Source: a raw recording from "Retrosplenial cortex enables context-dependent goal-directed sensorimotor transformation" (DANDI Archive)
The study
Thirsty head-fixed mice can earn water by licking within 1 s of a 3 ms whisker deflection, but only during one of two background noises, which alternate every 20 trials; licking after a tone is always rewarded. The authors ask how context changes cortical activity between sensation and movement.

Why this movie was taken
It is one of many sessions, not chosen for its content. Awake mouse PB185 (female, C57BL/6; exact line inferred) carries jRGECO1a, brighter with more neuronal population calcium. One widefield dF/F panel shows left dorsal cortex through the skull: anterior right, lateral up, midline along the bottom. Approximate atlas positions (x from left, y from top, %): whisker S1 36,42; whisker S2 34,26; tongue/jaw S1 61,41; tongue/jaw M1 74,52; whisker M1/M2 70,81; retrosplenial 43,90. Clip 0-29.85 s, 0.15 s per frame (15 raw frames averaged), 27.8 µm per original pixel, enlarged 2x. Brown noise (whisker rewarded); whisker deflection 2.9 s, first lick about 3.2 s, water; no-stimulus trials 10.6, 19.7 and 29.1 s, without lick responses. Other movements are unlisted. Baseline is each pixel's 25th percentile; no haemodynamic or motion correction, so blood and movement also alter brightness. Single cells are unresolved; the top right corner is outside the brain.

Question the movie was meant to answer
Where and when does cortical brightness change, if at all, around the stimulus, licking and no-stimulus trials?

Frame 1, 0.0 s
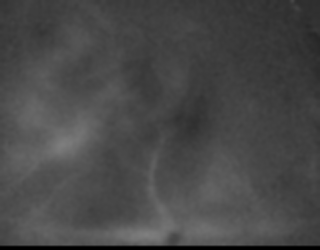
The dorsal cortex of this awake, thirsty mouse is in an uneven, low-level state about 2.9 s before the whisker deflection. In its neurons, spikes and synaptic input admit calcium, which binds jRGECO1a and brightens it over tens to hundreds of milliseconds, so each patch reports a pooled population (including neuropil) rather than single cells.

From other work, a whisker deflection travels through brainstem and thalamus to whisker S1 and S2, then reaches whisker motor cortex. Licking engages tongue/jaw motor and sensory areas, and the tongue's movement returns sensory input. Here brown noise makes the whisker stimulus worth a lick, so the question is whether and where the sensory response spreads toward action.

For now, whisker S1 and S2 show no distinct focus. Signal is highest in posterior cortex behind whisker S1, probably visual or parietal association areas, and along the midline at retrosplenial cortex. It is mildly raised around medial whisker motor cortex and lowest just medial to tongue/jaw S1. This could be spontaneous activity tied to arousal or small movements, which one frame cannot show. The bright branching line rising from the midline follows a blood vessel, so blood volume or brain motion, not neurons, probably sets its contrast.

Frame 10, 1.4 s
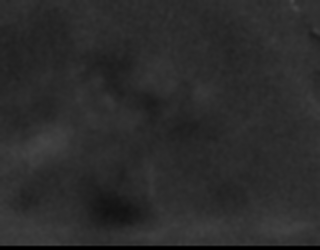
The dorsal cortex goes through a brief local silence, a spontaneous activation and then a widespread lull, all before the whisker deflection. At 0.15 s two patches fall dark, one between whisker S1 and tongue/jaw S1 and one in probable forelimb S1, and both recover within another 0.15 s. By 0.3 s posterolateral cortex behind whisker S2, probably auditory or temporal association cortex, brightens most. Posterior and midline areas rise more mildly, while whisker S1, tongue/jaw S1 and lateral frontal cortex stay below their starting level.

The lateral focus fades over the next 0.6 s, leaving a weak patch medial to whisker S1, in probable hindlimb/trunk S1. Signal then falls across the field by 1.2 s, lowest in far-posterior, probably visual, cortex and in retrosplenial cortex. By 1.4 s the former has partly recovered; retrosplenial cortex remains low.

This regional sequence suggests shifting population activity, perhaps linked to arousal, small movements or an incidental sound, with calcium clearing as firing drops. The rapid changes are unlike slow blood flow alone, but movement could contribute. The stimulus will therefore meet a fluctuating cortex, not a steady baseline.

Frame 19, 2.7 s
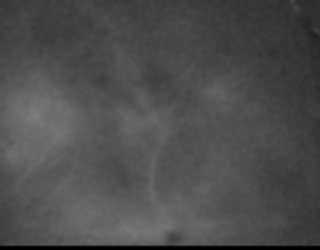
The cortex climbs out of its lull through several spontaneous, regionally distinct activations, still before the whisker deflection. Small foci appear in whisker S1 and tongue/jaw S1 by 1.5 s. By 1.8 s they form a patchy band across somatosensory cortex, strongest just behind tongue/jaw S1, while retrosplenial cortex stays low. The band then breaks up: whisker S1 is dim at 2.2 s as tongue/jaw S1 brightens again.

Between 2.2 and 2.4 s retrosplenial and posteromedial cortex switch from low to raised signal. By 2.7 s posterior cortex behind whisker S1, probably visual, has become the broadest active region, and tongue/jaw S1 keeps a weaker focus.

Neither the deflection nor the first listed lick can explain this. Whisking, jaw or body movement probably drove the somatosensory patches, with an arousal shift recruiting posterior areas, though unrecorded behaviour leaves this open. The clearer midline vessel suggests blood or motion adds to the general rise. Whisker S1 thus approaches the stimulus partly recovered, in a cortex already active elsewhere.

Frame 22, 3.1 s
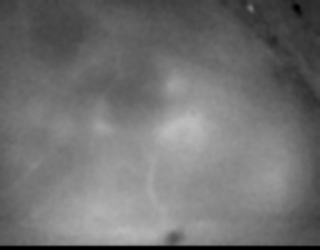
The cortex moves from a local sensory response to widespread activation as the mouse turns the whisker deflection into a lick. At 2.9 s, tongue/jaw S1 and posterior cortex are mainly strengthening their earlier activity. By 3.0 s a small new focus appears in posterior whisker S1, in the right place and time for the thalamic volley from the deflected whisker. A weaker patch appears beside whisker S2 in the same frame. Paired S1 and S2 foci are the usual first response to a single-whisker deflection in trained mice (PMC8285666), though 0.15 s averaging cannot show which comes first. Retrosplenial and neighbouring posteromedial cortex also strengthen, having begun to rise earlier, so the stimulus may not be the sole cause.

By 3.1 s signal jumps almost everywhere. It is strongest medial to tongue/jaw S1, probably in limb somatosensory cortex, with high retrosplenial signal and a second peak in anterior frontal cortex, probably secondary motor areas that in other work help plan licking. The whisker focus persists with a small medial shift. Preparation, early jaw or limb movement and arousal could all contribute; this frame may include the first lick. Sharpened edges beyond the brain indicate motion too, though the distinct foci favour neuronal calcium.

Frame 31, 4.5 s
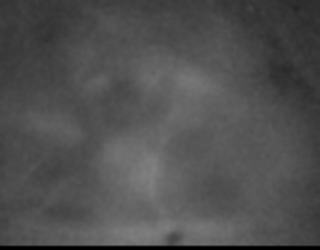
The cortex shifts from stimulus detection to licking and body movement, then quiets abruptly. By 3.3 s, around the first lick, signal peaks just behind tongue/jaw S1 and medially in probable forelimb S1, while frontal cortex stays raised. Tongue and jaw contact, water and posture could drive these sensory populations alongside motor commands. The whisker S1 focus fades by 3.6 s, as expected after a 3 ms input.

By 3.6 s activity extends posteromedially into probable hindlimb or trunk S1, suggesting body movement joins the licking. Medial whisker motor cortex stays comparatively low. The limb and trunk areas then fade, leaving the orofacial focus dominant at 4.1–4.2 s, consistent with continued licking or drinking.

Between 4.2 and 4.5 s signal falls almost everywhere, leaving weak orofacial and trunk patches and a faint focus near the whisker S1–S2 border. Probably movement paused and calcium cleared; detail outside the brain fades too, so reduced motion likely exaggerates the drop.

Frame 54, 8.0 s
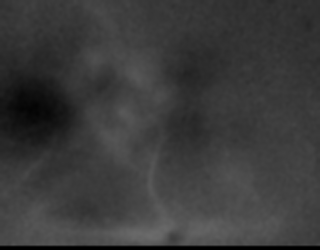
The cortex moves out of the licking episode into spontaneous-like activity, then a regional silence. At 4.7 s the limb and frontal areas rebound briefly as a separate focus brightens in posterolateral, probably visual, cortex. By 5.1 s the orofacial and trunk patches have largely faded while the visual focus remains. By 5.7 s lateral, probably auditory or temporal, cortex joins it, and by 6.3 s so does cortex between whisker S1 and tongue/jaw S1, with a weaker spot in tongue/jaw S1. Whisker S1 shares a brighter patch at 6.8 s. With no listed event here, whisking, posture or arousal may drive these areas.

The midline vessel tree stands out most at 5.7 s, about 2 s after the licking activity; oxygenated blood reaching the veins is plausible, though motion could contribute.

Activity sinks by 7.2 s, first in orofacial and frontal cortex. The probable visual area is active again by 7.7 s, then within 0.3 s becomes the darkest region by 8.0 s, while weak patches persist around whisker S1. So fast and focal a drop suggests neurons falling silent together and calcium clearing, perhaps deepened by delayed blood inflow absorbing light.

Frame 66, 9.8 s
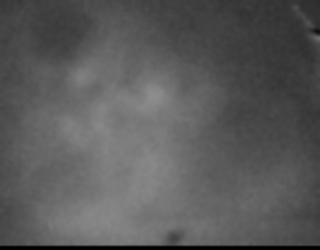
The cortex recovers from its regional silence, first in local sensory patches and then in a broad activation. Posterior, probably visual, cortex stays deeply depressed through 8.2 s, recovers partly by 8.6 s, and holds a weak focus by 8.9 s. That speed favours resumed neuronal firing over blood flow alone.

Whisker S1 regains a focus by 8.6 s, and the activity lies slightly further anterior by 9.2 s. With no deflection delivered, spontaneous whisking or facial movement could drive it. By 9.4 s separate patches span the area from posterior cortex to just lateral of tongue/jaw S1, and anteromedial frontal cortex rises weakly.

By 9.8 s signal jumps across somatosensory, posteromedial and retrosplenial cortex, with a peak between whisker S1 and tongue/jaw S1, while anterolateral cortex lags. This precedes the no-stimulus trial at 10.6 s, so the trial cannot be its cause. Body movement with arousal is the likeliest source; the sharpened edge at the brain's anterolateral border indicates motion, which may inflate the rise.

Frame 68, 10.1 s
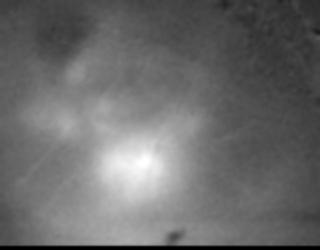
The cortex narrows its broad activation into one intense focus, probably in hindlimb and trunk S1, suggesting the mouse makes a postural or hindlimb movement. This area, medial to whisker S1 and lateral to retrosplenial cortex, is only mildly raised at 9.8 s, brightens sharply by 9.9 s and is by far the strongest region at 10.1 s. Synchronous firing from touch and muscle feedback, along with motor commands, would load many neurons with calcium this quickly.

A weaker arm reaches probable forelimb S1, and small patches strengthen in posterior whisker S1 and probable visual or association cortex behind it. The earlier peak between whisker S1 and tongue/jaw S1 fades, and frontal cortex stays comparatively low, so this does not resemble the licking episode.

The no-stimulus trial is still 0.5 s away. Fine vessel-like lines and speckle sharpen by 10.1 s, which supports body movement, but so focal a rise favours neuronal calcium over displacement alone.

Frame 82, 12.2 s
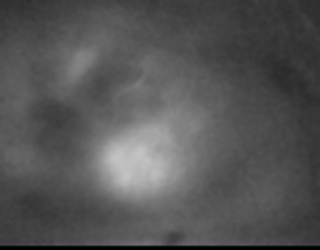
The mouse probably sustains a bout of body movement, and its limb and trunk cortex stays active for about two seconds. The hindlimb/trunk S1 focus is already at the display ceiling by 10.4 s, before the 10.6 s no-stimulus trial, and spreads anterolaterally into probable forelimb S1, which peaks at 10.5 s, also before the trial. Hindlimb/trunk S1 stays near that ceiling until 12.0 s, so its true peak is hidden. Signal dips everywhere at 11.4 s, recovers at 11.7 s and falls by 12.2 s, when hindlimb/trunk S1 is still the strongest area. The dip and recovery, matched by motion-sharpened edges beyond the brain, suggest two bursts of movement, with repeated touch and muscle feedback reloading calcium.

Whisker S1 stays comparatively dim and frontal cortex low, so no stimulus-like or licking-like sequence follows the trial. Just behind whisker S2, an elongated focus, perhaps auditory cortex hearing the movement or S2 body representation, outlasts the posterior visual/association patch, which turns dark by 12.2 s.

The edge sharpening fades as the bout wanes. Delayed blood inflow may deepen the wider dimming, alongside reduced firing.

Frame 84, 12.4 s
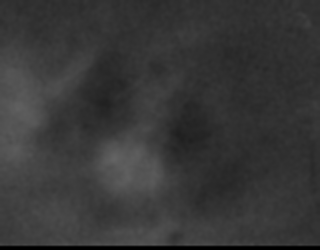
The limb and trunk cortex shuts down as the probable movement bout ends. Between 12.2 and 12.4 s the hindlimb/trunk S1 focus falls from about 7% to 2%. Its anterolateral extension lasts until 12.3 s, then disappears, and probable forelimb S1 becomes one of the darkest areas. Sensory feedback and motor drive have probably stopped together, leaving neurons to pump out calcium. The drop is faster than jRGECO1a's half-decay of about 0.4 s after visual stimulation (PMC4846379), so delayed blood inflow or the brain settling may steepen it. The thin vessel-like line in whisker S1 also vanishes, which fits less motion.

The focus behind whisker S2 fades alongside, and whisker S1 darkens further. Far-posterior, probably lateral visual, cortex instead holds a modest signal and brightens slightly at its anterior edge, while the dark patch in front of it deepens and extends toward whisker S1. This regional difference argues against a uniform optical dimming and suggests visual activity is resuming there as body-related input ends.

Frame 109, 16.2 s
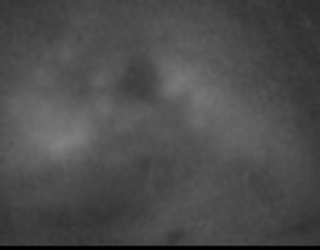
The cortex moves from the limb/trunk bout into posterior–orofacial activity, with no listed event to explain it. By 13.1 s the hindlimb/trunk focus is gone, a small patch appears near the whisker S1–S2 border and probable visual cortex is broadly active. Tongue/jaw S1 joins by 13.4 s and strengthens by 13.7 s.

The midline vessel tree and the midline brighten together from 12.8 s, most strongly at 13.2 s, about 2 to 3 s after the height of the limb/trunk activity. The similar lag after licking favours a delayed blood response, probably oxygenated blood reaching the draining veins.

By 14.3 s posterior cortex falls deeply dark within about 0.15 s while tongue/jaw S1 stays active, so the silence is regional; delayed blood inflow may deepen it but is too slow to start it. A second focus appears between whisker S1 and tongue/jaw S1 at 15.0 s and is brightest at 15.3 s, when visual cortex has already rebounded. Tongue/jaw S1 peaks at 15.6 s, with activity reaching toward tongue/jaw M1, perhaps during unlisted jaw or tongue movement. By 16.2 s the orofacial activity has weakened and spread out; visual cortex remains active and retrosplenial cortex low.

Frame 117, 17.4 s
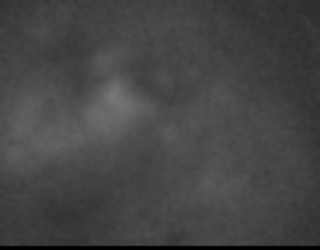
The somatosensory face map is active without any listed stimulus: activity moves among orofacial and whisker patches, then ends up in whisker S1. A focus just posterolateral to tongue/jaw S1 at 16.4 s gives way to one within tongue/jaw S1, which is strongest at 16.6–16.8 s. A smaller focus in medial whisker S1 appears by 16.6 s and fades, followed at 17.0 s by one between the two areas. At 17.1 s a patch brightens near the whisker S1–S2 border, and at 17.2 s whisker and tongue/jaw patches are active together. By 17.4 s tongue/jaw S1 has lost its focus and whisker S1 holds the clearest activity.

Such short-lived, separate patches suggest local populations firing in overlapping bursts rather than a clean jaw-to-whisker sequence. Jaw and whisker movements could drive them, although spontaneous waves within S1 could look similar. Whisker S1 can therefore light up without a deflection, and frontal cortex shows no licking-like surge.

Probable visual cortex stays broadly active until 17.0 s, then fades. Retrosplenial cortex rises only weakly and transiently, consistent with limited recruitment beyond sensory areas.

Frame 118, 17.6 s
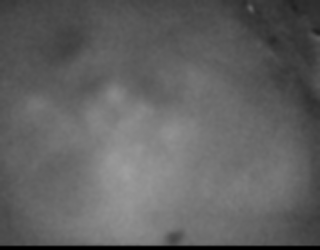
The cortex jumps within about 0.15 s from a local whisker S1 patch to near-global activation, probably as the mouse starts a body movement with a rise in arousal. Signal climbs most medial to whisker S1, in probable hindlimb/trunk S1 and neighbouring parietal cortex, and reaches retrosplenial cortex, which had been among the quietest areas. A smaller focus brightens in probable forelimb S1, and anterior frontal cortex rises too, while the cortex behind whisker S2 lags.

Whisker S1 keeps its small focus, so the activity already there may have been early whisking before the body moved, though the order could be coincidental.

The next no-stimulus trial is 2 s away, so this is self-generated. It resembles the surge at 9.8 s, and its frontal rise shows that such recruitment, also seen at 3.1 s, is not specific to a whisker-triggered lick. Sharpened edges beyond the brain point to motion, which probably inflates the general rise.

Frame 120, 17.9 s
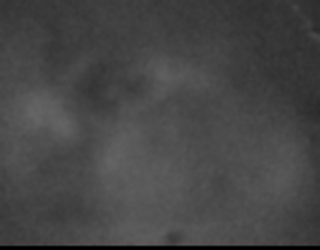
The cortex ends its near-global activation within about 0.3 s, so the mouse probably makes a brief twitch or postural adjustment rather than a sustained bout. At 17.7 s activity breaks into separate foci: one just posterolateral to tongue/jaw S1, one anteromedial to whisker S1, and continuing patches in probable hindlimb/trunk and forelimb S1. Facial and body feedback arriving together could drive these, while the whisker S1 focus is already lost. Anterior frontal cortex stays raised, as retrosplenial cortex begins to fall.

By 17.9 s signal drops almost everywhere, and whisker S1 becomes one of the darkest areas. Probable visual cortex is now the clearest active region, with weak remnants in orofacial, trunk and frontal areas. So uneven a pattern suggests real regional differences in firing, but a general fall within 0.15 s outpaces jRGECO1a's usual decay; fading detail beyond the brain suggests that settling motion exaggerates it. Unlike the surge at 9.8 s, this one does not develop into prolonged limb/trunk activity.

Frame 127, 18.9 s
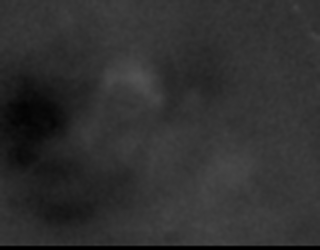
The cortex follows its brief global surge with local activity in whisker cortex, while visual cortex switches from active to silent. Retrosplenial and posteromedial cortex fall dark first, at 18.0 s, and recover within about 0.15 s. Whisker S1, among the darkest areas at 17.9 s, regains activity at its edges by 18.0 s and forms an arc by 18.1 s, from near the S2 border toward tongue/jaw S1. The arc splits into two foci at 18.3 s, rejoins as a broader, brighter patch at 18.4 s and fades by 18.6 s; a new arc in anterior whisker S1 is bright at 18.8 s. With no deflection delivered, bouts of whisking could drive these; a weak frontal patch between tongue/jaw M1 and whisker motor cortex from 18.6 s fits but does not prove this.

Probable visual cortex is still active at 18.4 s, turns dark by 18.6 s and deepens by 18.9 s, with nearby posteromedial cortex darkening too. Similar silences at 8.0 and 14.4 s also followed visual activity, suggesting the network repeatedly shuts down after firing. Blood inflow after the surge may deepen the drop, but its speed and confinement to posterior cortex favour reduced firing.

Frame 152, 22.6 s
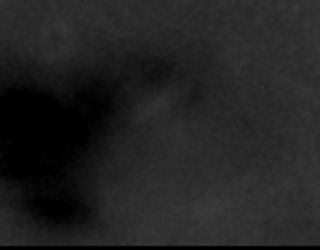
The cortex passes through silences that move between regions, a modest widespread rise, then the most extensive posterior depression so far. At 19.1–19.2 s a focus in probable auditory or temporal cortex flares as the dark visual patch shrinks. By 19.5 s a new silence sits between whisker S1 and tongue/jaw S1, beside a focus near the whisker S1–S2 border. It takes in tongue/jaw S1 by 19.7 s and reaches the display floor there by 19.8 s, when probable visual cortex is already active again, and it is broadest at 20.1 s. This silence began before the 19.7 s no-stimulus trial, and no licking-like activation follows.

Tongue/jaw S1 recovers by 20.4 s and forms a focus at 21.0 s. Signal then rises widely at 21.3 s, more slowly and less than at 17.6 s, and narrows by 21.5–21.6 s to probable hindlimb/trunk and forelimb S1. Movement or arousal could explain this, but detail beyond the brain does not sharpen.

Visual cortex darkens by 21.6 s, while limb cortex is still bright, and the anterior edge of whisker S1 and retrosplenial cortex follow by 22.1 s. Whisker S1 and visual cortex rebound briefly at 22.4 s before posterior cortex sinks to the display floor by 22.6 s, hiding its true depth. Reversals this quick favour network-wide falls in firing; blood inflow could only deepen them.

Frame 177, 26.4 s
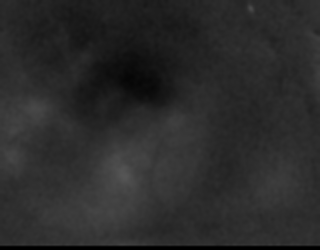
The cortex leaves its deep posterior silence and alternates between local activity and silence before another probable body movement. At 23.1 s a second silence opens between whisker S1 and tongue/jaw S1; both lift by 23.4 s, retrosplenial and posteromedial cortex leading. A focus between whisker S1 and tongue/jaw S1 appears at 23.9 s but is replaced by a dark patch by 24.6 s. Probable visual cortex is active at 24.6 s, dark from 25.0 to 25.2 s and active again by 25.4–25.5 s, when a compact focus flares just anterolateral to whisker S1. A patchy band fills the orofacial zone by 25.8 s. Reversals within about 0.15–0.3 s are too quick for blood flow alone, so populations probably fire and fall silent together, as in quiet wakefulness. No surge is seen just before the 25.2 s silence, so blood inflow after surges is not needed to trigger it.

At 26.1–26.2 s cortex between whisker S1 and tongue/jaw S1, the zone of the 25.5 s focus, drops to the display floor while visual cortex stays active. By 26.4 s this silence is lifting as probable hindlimb/trunk S1 and anterior frontal cortex rise. Slightly sharpened detail beyond the brain supports movement. With no trial until 29.1 s, this is probably self-generated.

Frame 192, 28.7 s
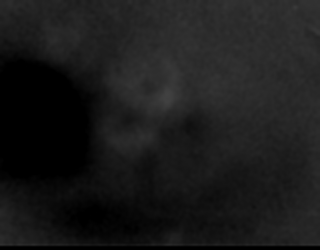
The cortex ends its body-related activation within 0.3 s, cycles through local activity and falls into a deep posterior silence before the 29.1 s no-stimulus trial. Probable hindlimb/trunk S1 is quiet by 26.7 s, when retrosplenial and posterior cortex are dark too, suggesting a brief adjustment rather than a sustained bout.

Tongue/jaw S1 is active at 27.2 s, probable auditory/temporal cortex behind whisker S2 at 27.4–27.6 s, and a compact focus between whisker S1 and tongue/jaw S1 at 27.9 s, alongside retrosplenial cortex. Whisker S1 holds weaker patches, perhaps from spontaneous whisking or facial movement.

Probable visual cortex flips several times: at the display floor at 27.0 s, active at 27.4 s, dark at 27.6–27.9 s and active at 28.2 s. Probable hindlimb/trunk and forelimb S1 also light up together at 28.0–28.2 s, at least as strongly as at 26.4 s, so another limb or posture adjustment is possible. By 28.5 s visual cortex is at the display floor again, and by 28.7 s this silence is at its widest, while whisker S1 keeps weak patches. Such fast regional reversals suggest neurons firing together and then falling silent; blood inflow may deepen the drop but is too slow to explain it alone. The silence precedes the trial, so the trial cannot be its cause.

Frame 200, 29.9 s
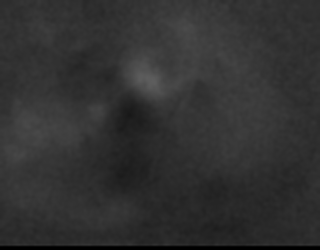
The cortex leaves its deep posterior silence, passes through another movement-like surge that starts just before the 29.1 s no-stimulus trial, then returns to local activity. Probable visual cortex lightens at 28.8 s but relapses to a dark patch by 28.9 s, while retrosplenial cortex begins to recover. In that same frame signal jumps in probable hindlimb/trunk and forelimb S1, with a separate anterior frontal patch, and the pattern changes little at 29.1 s, as cortex between whisker S1 and tongue/jaw S1 lags. The trial therefore did not start the surge. With no deflection and no lick response, a spontaneous postural movement probably drives it; sharpened detail beyond the brain agrees.

The surge fades over about 0.3 s. Probable visual cortex then becomes the strongest region at 29.7 s and weakens by 29.9 s, when a compact focus appears anterolateral to whisker S1 beside a dark patch, perhaps from facial movement.

Across the clip, only the 2.9 s trial gave the expected sequence of whisker, then orofacial activity. The limb and frontal surges recur without stimulus or listed licking, so one trial cannot separate decision signals from movement and arousal.

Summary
Neuronal firing and synaptic input admit calcium, so jRGECO1a reports pooled activity across the dorsal cortex. In this mouse the cortex was never at rest: sensory patches formed and faded before any stimulus (0–2.7 s). After the deflection at 2.9 s, posterior whisker S1 gained a small focus by 3.0 s, with a weaker one beside whisker S2, and by 3.1 s activity was widespread, including frontal cortex. Around licking, orofacial and probable limb S1 dominated (3.3–4.2 s), then fell abruptly by 4.5 s, as expected if movement paused.

The cortex then ran largely on its own events. Probable hindlimb/trunk S1 stayed strongly active from 9.9 to 12.2 s, probably during body movement, and shut down by 12.4 s. A brief global surge came at 17.6 s, and weaker limb-centred rises at 21.3, 26.4, 28.1 and 28.9 s. Between them, face and whisker S1 fired in short-lived patches, and regions fell repeatedly silent: posterior cortex (8.0, 14.4, 18.9, 22.6, 25.2, 27.0, 27.6 and 28.5 s) and the zone around tongue/jaw and whisker S1 (19.8–20.1 and 26.1 s).

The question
The movie answers it partly. Brightness rose locally in whisker S1 and, more weakly, beside S2 at 3.0 s, almost everywhere at 3.1 s, and in orofacial and limb S1 at 3.3–4.2 s. No-stimulus trials brought no whisker-then-licking sequence: limb cortex was already active before 10.6 s, orofacial silence had begun before 19.7 s, and the last surge started just before 29.1 s. A similar frontal and limb surge at 17.6 s came without a listed lick, so the 3.1 s spread cannot be called a decision signal. In a calcium-insensitive control mouse from this dataset, brightness also changed broadly by up to about 1% per frame, but small patches hardly changed. The local foci and silences here are therefore mostly neuronal, while the broad rises, especially the weak late ones, need not be. One whisker trial in one context, uncorrected for blood and motion, cannot test the effect of context.

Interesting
1. Probable visual cortex repeatedly goes silent, often just after activity there, and can reverse within about 0.15–0.3 s. This could be synchronised down-states of quiet wakefulness. I am fairly confident that the drops are regional and neuronal, less of their cause. Test with local electrophysiology, pupil tracking and haemodynamic correction.

2. A compact focus recurs just anterolateral to whisker S1, with no deflection (clearest at 15.3, 25.5, 27.9 and 29.9 s), and much the same zone falls silent at 0.15, 22.1 and 26.1 s. Another session of this mouse shows a similar focus. It may be the small-whisker or lip map, whose population fires and falls silent as a unit. Confidence is moderate for the recurrence, low for the identity, since the atlas fit is approximate. Test with face video, mapping by lip touch and recordings of inhibitory neurons.

3. The midline vessel tree stands out about 2–3 s after licking and after the limb activity (5.7 and 13.2 s). This could be oxygenated blood reaching draining veins. Similar vessel trees brighten and darken in the calcium-insensitive mouse, so calcium is not needed. Confidence in the lag is low: there are two examples, the tree is also clear at 0.0 s, and no such rise follows the 17.6 s surge. Test with simultaneous reflectance imaging.

